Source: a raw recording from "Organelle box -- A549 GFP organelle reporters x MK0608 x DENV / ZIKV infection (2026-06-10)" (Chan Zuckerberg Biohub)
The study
Live A549 human lung adenocarcinoma cells carrying one GFP organelle marker and one mCherry virus reporter are filmed with or without dengue or Zika virus, and with MK-0608 (an inhibitor of viral genome replication) or its solvent DMSO.

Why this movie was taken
It is one field of nine from uninfected well 05, given 30 µM MK-0608; companion wells are uninfected with DMSO, or Zika-infected with either treatment. Top left: GFP-SEC61B (endoplasmic reticulum marker), a maximum projection that may not span the cells' whole depth. Top right: label-free phase, one plane. Bottom left: mCherry pAL17, a Zika translocation sensor; from general knowledge, such sensors are anchored in the endoplasmic reticulum and move into the nucleus once cut by the viral protease. Bottom right: merge, GFP green, mCherry magenta. Spinning-disk confocal, 0.352 µm per pixel. Only four frames, at 0, 6, 12 and 18 h after the first, so cells can move, divide or detach unseen. Fluorescence is shown at gamma 0.7 with fixed contrast and can saturate; bleaching, drift and focus are uncorrected. Fields of one well may overlap.

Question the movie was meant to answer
Without virus but with MK-0608, how do the cells, the endoplasmic reticulum marker and the sensor look over 18 h, and does anything change?

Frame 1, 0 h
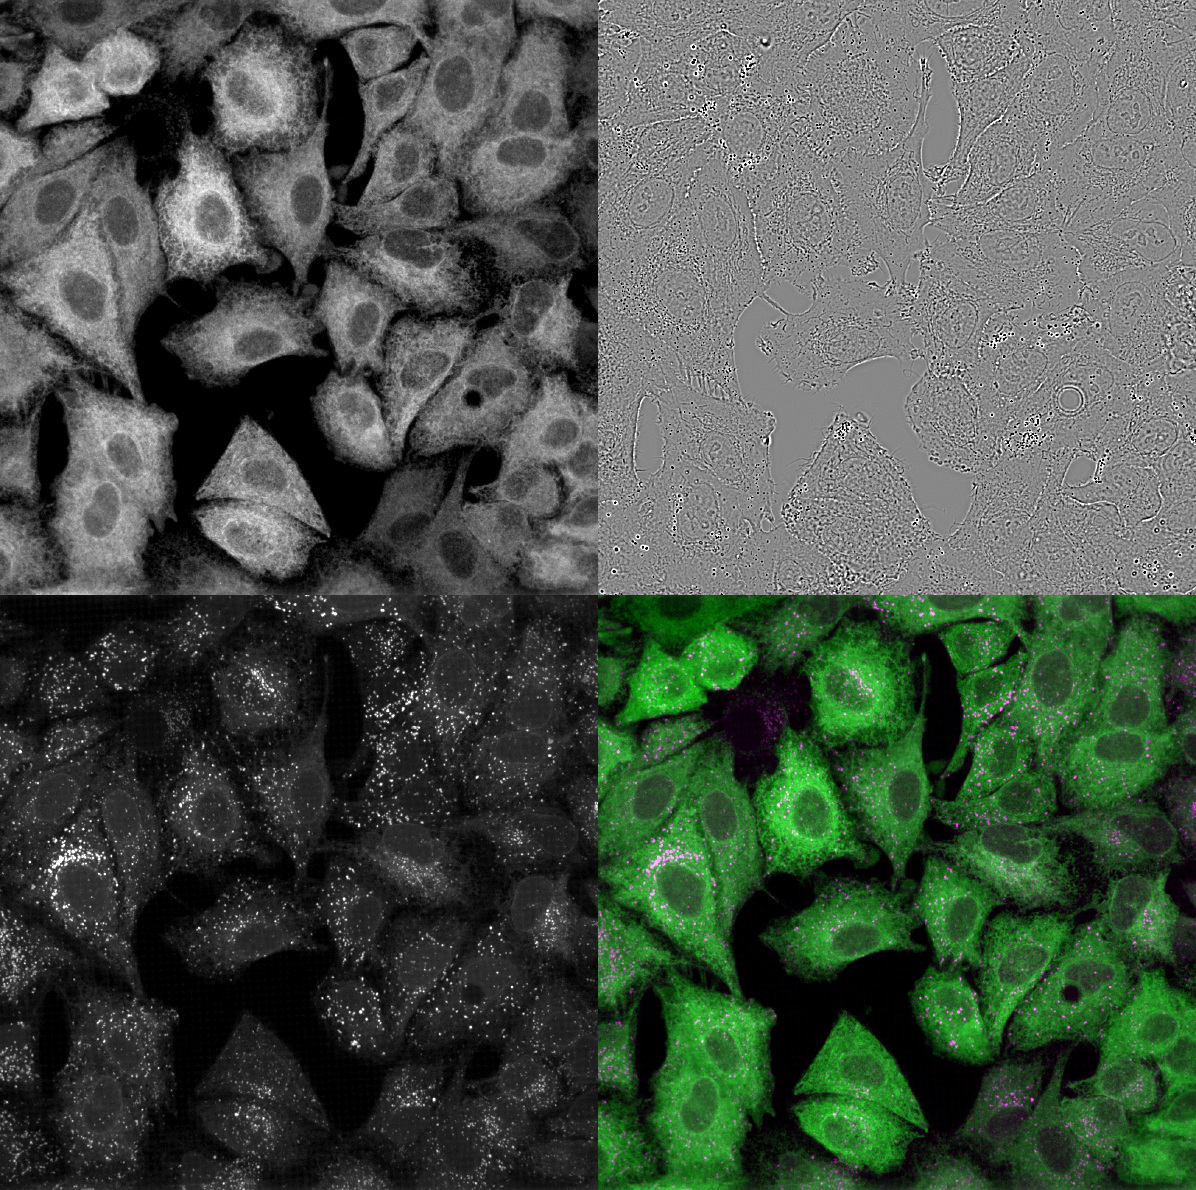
These A549 lung epithelial cells carry two reporters on or near the endoplasmic reticulum (ER). SEC61B is part of the translocon through which new secretory and membrane proteins enter the ER. The Zika sensor probably sits on the same membrane until viral NS2B-NS3 protease cuts it, freeing mCherry for the nucleus. MK-0608, a nucleoside analogue, targets the viral polymerase. With no virus here, the movie probes whether drug-treated cells stay healthy and the sensor stays uncut.

At the start the cells are spread and attached in a nearly closed layer, with bare gaps over about 9% of the field into which they could move or grow. The ER looks ordinary: SEC61B is dense around the nucleus, thins to a lacy network at the edges, and outlines dark oval nuclei, whose envelope is continuous with the ER. Expression varies, and one cell has almost no SEC61B signal. Another holds a round vacuole about 6 µm wide that excludes both SEC61B and sensor and also appears as a ring in phase.

The sensor is faint through the cytoplasm and rims some nuclei. Most nuclei also carry weak mCherry, typically about three quarters as bright as the cytoplasm around them, and some outshine their cell's thin outer ER. With no viral protease present, this is a baseline, perhaps some free mCherry or ER above and below the nucleus. The bright puncta, clustered beside some nuclei, are probably lysosomes, where mCherry can be released from a fusion protein and persist (in other cells, PMC3931630); no lysosome marker tests this.

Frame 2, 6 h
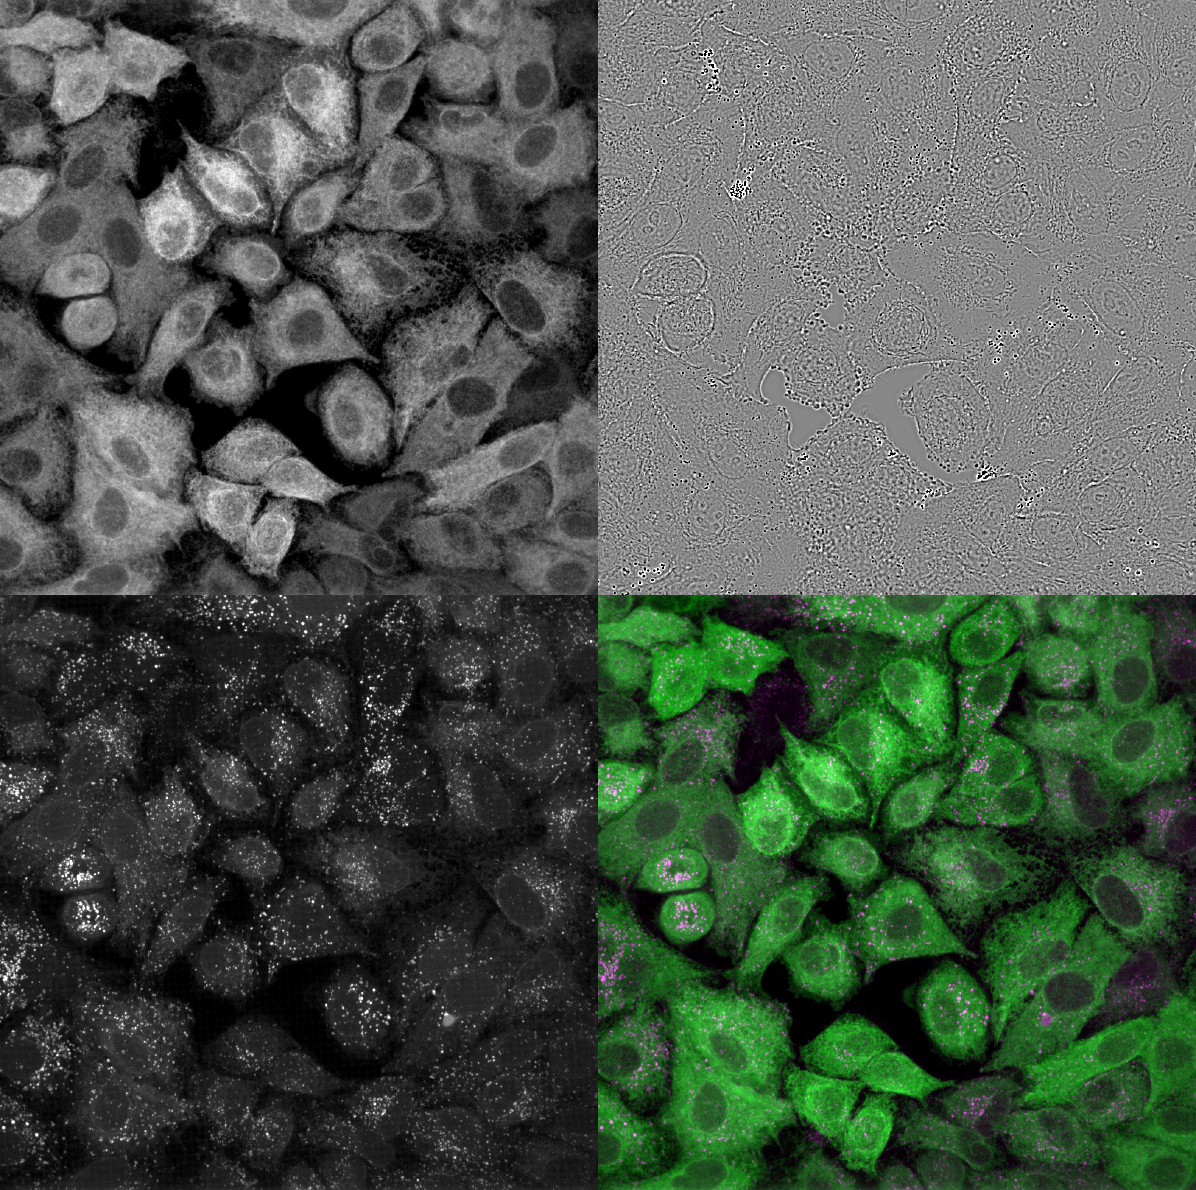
The drug-treated cells are still cycling and dividing. Beside a large spread cell, two rounded, similar-sized cells lie face to face, both rich in sensor puncta. They are probably sisters just finishing division, since a single cell with a dense punctum cluster lay there at 0 h. If so, the punctate compartments were shared between them. Elsewhere the pair below the bare gap has become a group of four smaller, closely packed cells, and where two very SEC61B-rich cells flanked the nearly SEC61B-negative cell there are now four, most simply explained by each dividing unseen.

Division, spreading and migration have together narrowed the bare area from about 9% to 3% of the field. MK-0608 therefore does not block mitosis, although some of these cells may already have finished copying their DNA before treatment.

SEC61B keeps its perinuclear density and lacy edge, and the nearly SEC61B-negative cell persists. The sensor still rims some nuclei, supporting an ER and nuclear-envelope location, and the weak mCherry over nuclei has not risen since 0 h. The large vacuole has gone. In what appears to be the same cell, at the same side of the nucleus, lies a smaller ER-poor compartment filled by a large sensor deposit. The vacuole may have shrunk or fused with sensor-filled lysosomes, but its identity is inferred from position alone.

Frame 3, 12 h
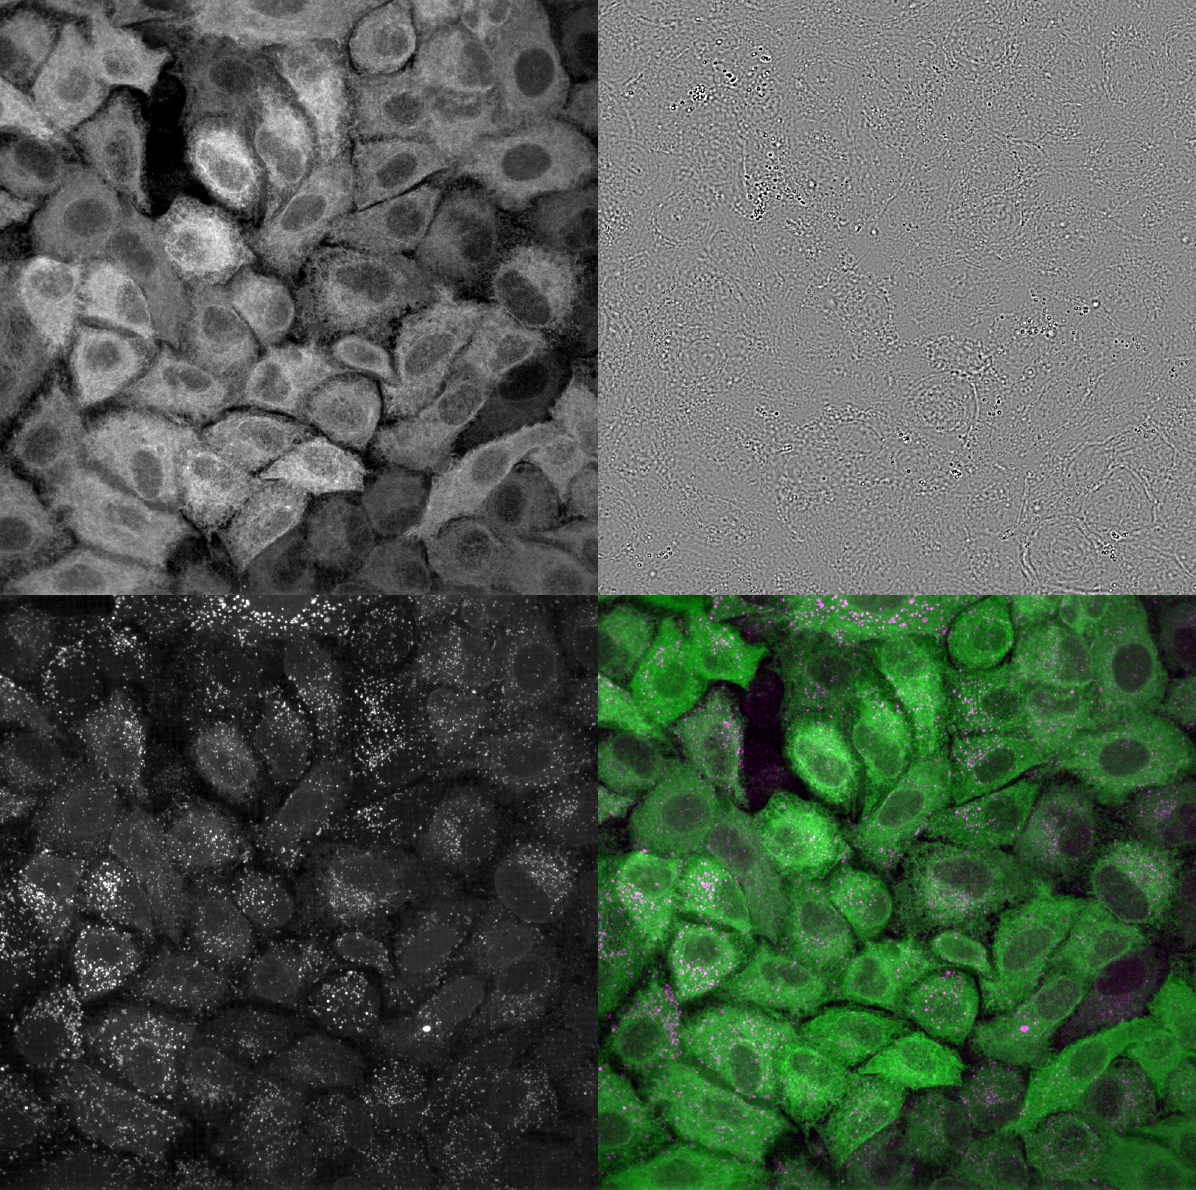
The drug-treated cells have closed the layer. Neighbours spread and moved into the central gap, and neither SEC61B nor the faint sensor background leaves any bare patch there. The remaining SEC61B-dark strip higher up is not a hole: phase texture and faint sensor signal there fit the persisting low-SEC61B cell.

The rounded sisters are gone, and flattened, punctum-rich cells with oval interphase nuclei occupy that area. They probably include both sisters, re-attached after division, though six hours is too long to match each one. The four-cell group below the former gap has also spread. Most cells therefore seem to recover from mitosis normally under MK-0608, and no clear mitosis is caught here. At the edge of the field, however, SEC61B outlines several small rimmed compartments close together, with sensor as weak inside as in nearby nuclei. They are probably lobed or divided nuclei, but no DNA marker decides.

The ER remains perinuclear and lacy, without obvious fragmentation. Sensor puncta persist, and the large deposit seen at 6 h is now brighter and more compact, perhaps an aggregate or lysosome, with no vacuole visible around it. Weak mCherry over nuclei remains at about three quarters of the perinuclear level, as at 0 h. It is a steady baseline, with no nuclear filling to suggest cleavage.

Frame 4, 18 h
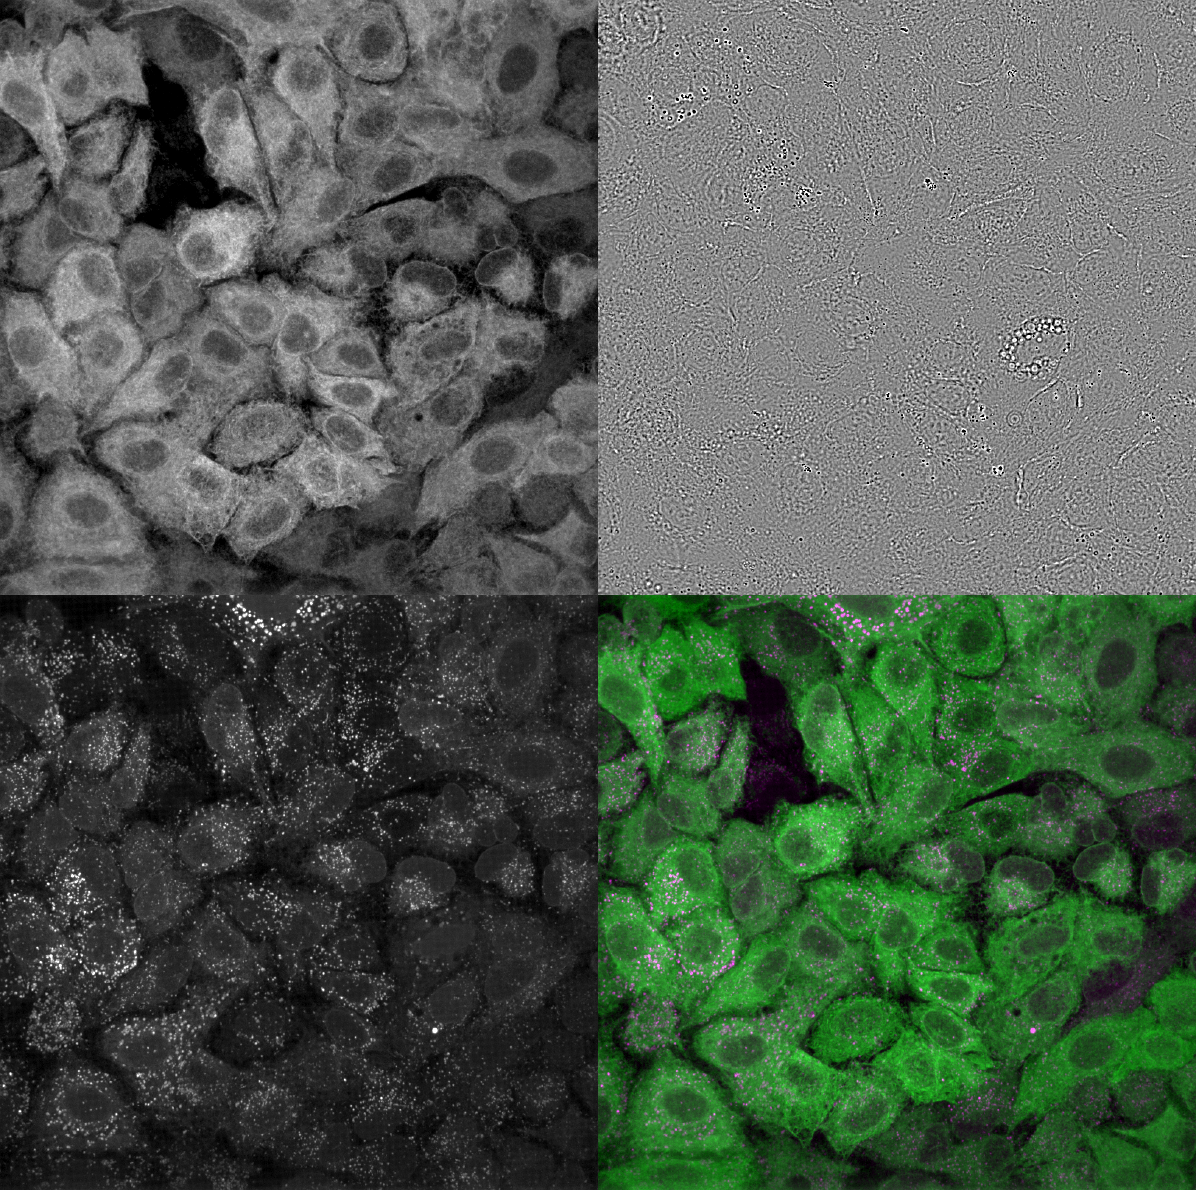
The drug-treated layer stays alive and crowded, and its cells probably still divide. Two large cells with off-centre nuclei each seem to have become a pair, with SEC61B and sensor puncta gathered on one side of each nucleus, although the divisions themselves went unseen.

A few individual cells look unusual. One is filled with round bodies about 1 to 2.5 µm wide that exclude SEC61B, refract strongly in phase and lack bright sensor; a few smaller ones already lay in it at 12 h. They are probably lipid droplets or vacuoles. Stress or nucleoside toxicity could drive this, but so could ordinary cell-to-cell variation. Next to the upper pairs, where a dim cell had one large off-centre nucleus at 12 h, a dim cell or cluster now shows several small, rimmed, ER-poor compartments. Their weak sensor signal matches that of neighbouring nuclei, whereas the large vacuole at 0 h excluded the sensor, so they are more likely fragments or lobes of a nucleus after a faulty division than vacuoles. Without a DNA marker this stays unproven. The compartments near the field edge at 12 h are also still there.

Elsewhere the ER stays perinuclear and lacy. Weak mCherry still lies over most nuclei, no stronger than at 0 h, including nuclei beside the dense ER. With no virus, this lasting background, perhaps free mCherry fragments or out-of-plane ER, is what infected wells should be judged against. This field alone cannot attribute the unusual cells to MK-0608.

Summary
These A549 cells make a SEC61B marker that joins the ER translocon and a Zika sensor probably held on ER membrane until viral protease cuts it. MK-0608 (7-deaza-2'-C-methyladenosine, PMC4862633) targets the viral polymerase, so without virus neither the protease nor the drug's main target is present. At 0 h the cells formed a nearly closed layer, about 9% bare, with a perinuclear, lacy ER, faint sensor in cytoplasm and weakly over nuclei, and bright puncta, probably lysosomal. By 6 h two rounded, punctum-rich cells, probably sisters finishing division, lay where one such cell had been; the pair below the central gap and a bright pair above it each seemed to have become four; and about 3% of the field was bare. By 12 h spreading, migration and division had closed the gaps, and flattened interphase cells occupied the sisters' area. By 18 h the layer was more crowded with smaller cells (roughly 50 nuclei by eye at 0 h, 60 at 6 h, 75 at 18 h), and two large cells had apparently each become a pair. The ER kept its overall organisation and the puncta persisted. One cell filled with refractile round bodies, and a few cells showed several small nucleus-like compartments.

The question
The movie answers partly. Over 18 h under MK-0608 the cells stay attached, spread and apparently divide; the 0 and 6 h frames show this best, and 12 and 18 h show the closed, crowded layer. SEC61B stays perinuclear and lacy in all four frames in most cells. The sensor stays cytoplasmic and rims some nuclei. Its weak nuclear signal holds at about 0.7 to 0.8 of the perinuclear level from 0 to 18 h, so it is a constant background; in an infected, untreated companion field nuclei reach about twice the perinuclear level by 12 h. Changes are mainly crowding, plus unusual single cells. Two uninfected DMSO fields from one well likewise close their gaps and contain weak nuclear sensor and clustered or lobed nuclear compartments, so none of these needs the drug. A mild effect on growth or nuclear shape is still not excluded, since rates were not compared across replicate wells and six-hour intervals could miss slowed division, or deaths followed by detachment.

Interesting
1. Two large cells at 12 h had ER and puncta on one side of the nucleus; at 18 h the cells in each apparent pair carry them on roughly the same side. Daughters may regain their mother's polarity, perhaps through neighbour contacts or the centrosome. Low to moderate confidence, since the divisions were unseen. Test: film every 10 minutes with centrosome and Golgi markers.

2. Punctum-rich cells persist in the area of the 6 h sisters through 18 h, so a heavy sensor load may pass through division as inherited lysosomes or aggregates. Moderate for persistence, low for identity. Test: track lineages with LysoTracker, and block lysosomal proteases.

3. One cell at 18 h holds many refractile bodies that exclude SEC61B. They could be lipid droplets, reflecting drug-induced mitochondrial stress or ordinary variation, or swollen endosomes. The triphosphate of the related 2'-C-methyladenosine stops RNA synthesis by mitochondrial RNA polymerase in vitro (PMC3499576), which makes a drug cause possible but unshown here. I am confident the bodies are present but not of their identity. Test: stain with a neutral-lipid dye and a late-endosome marker, and count such cells in drug and DMSO wells.

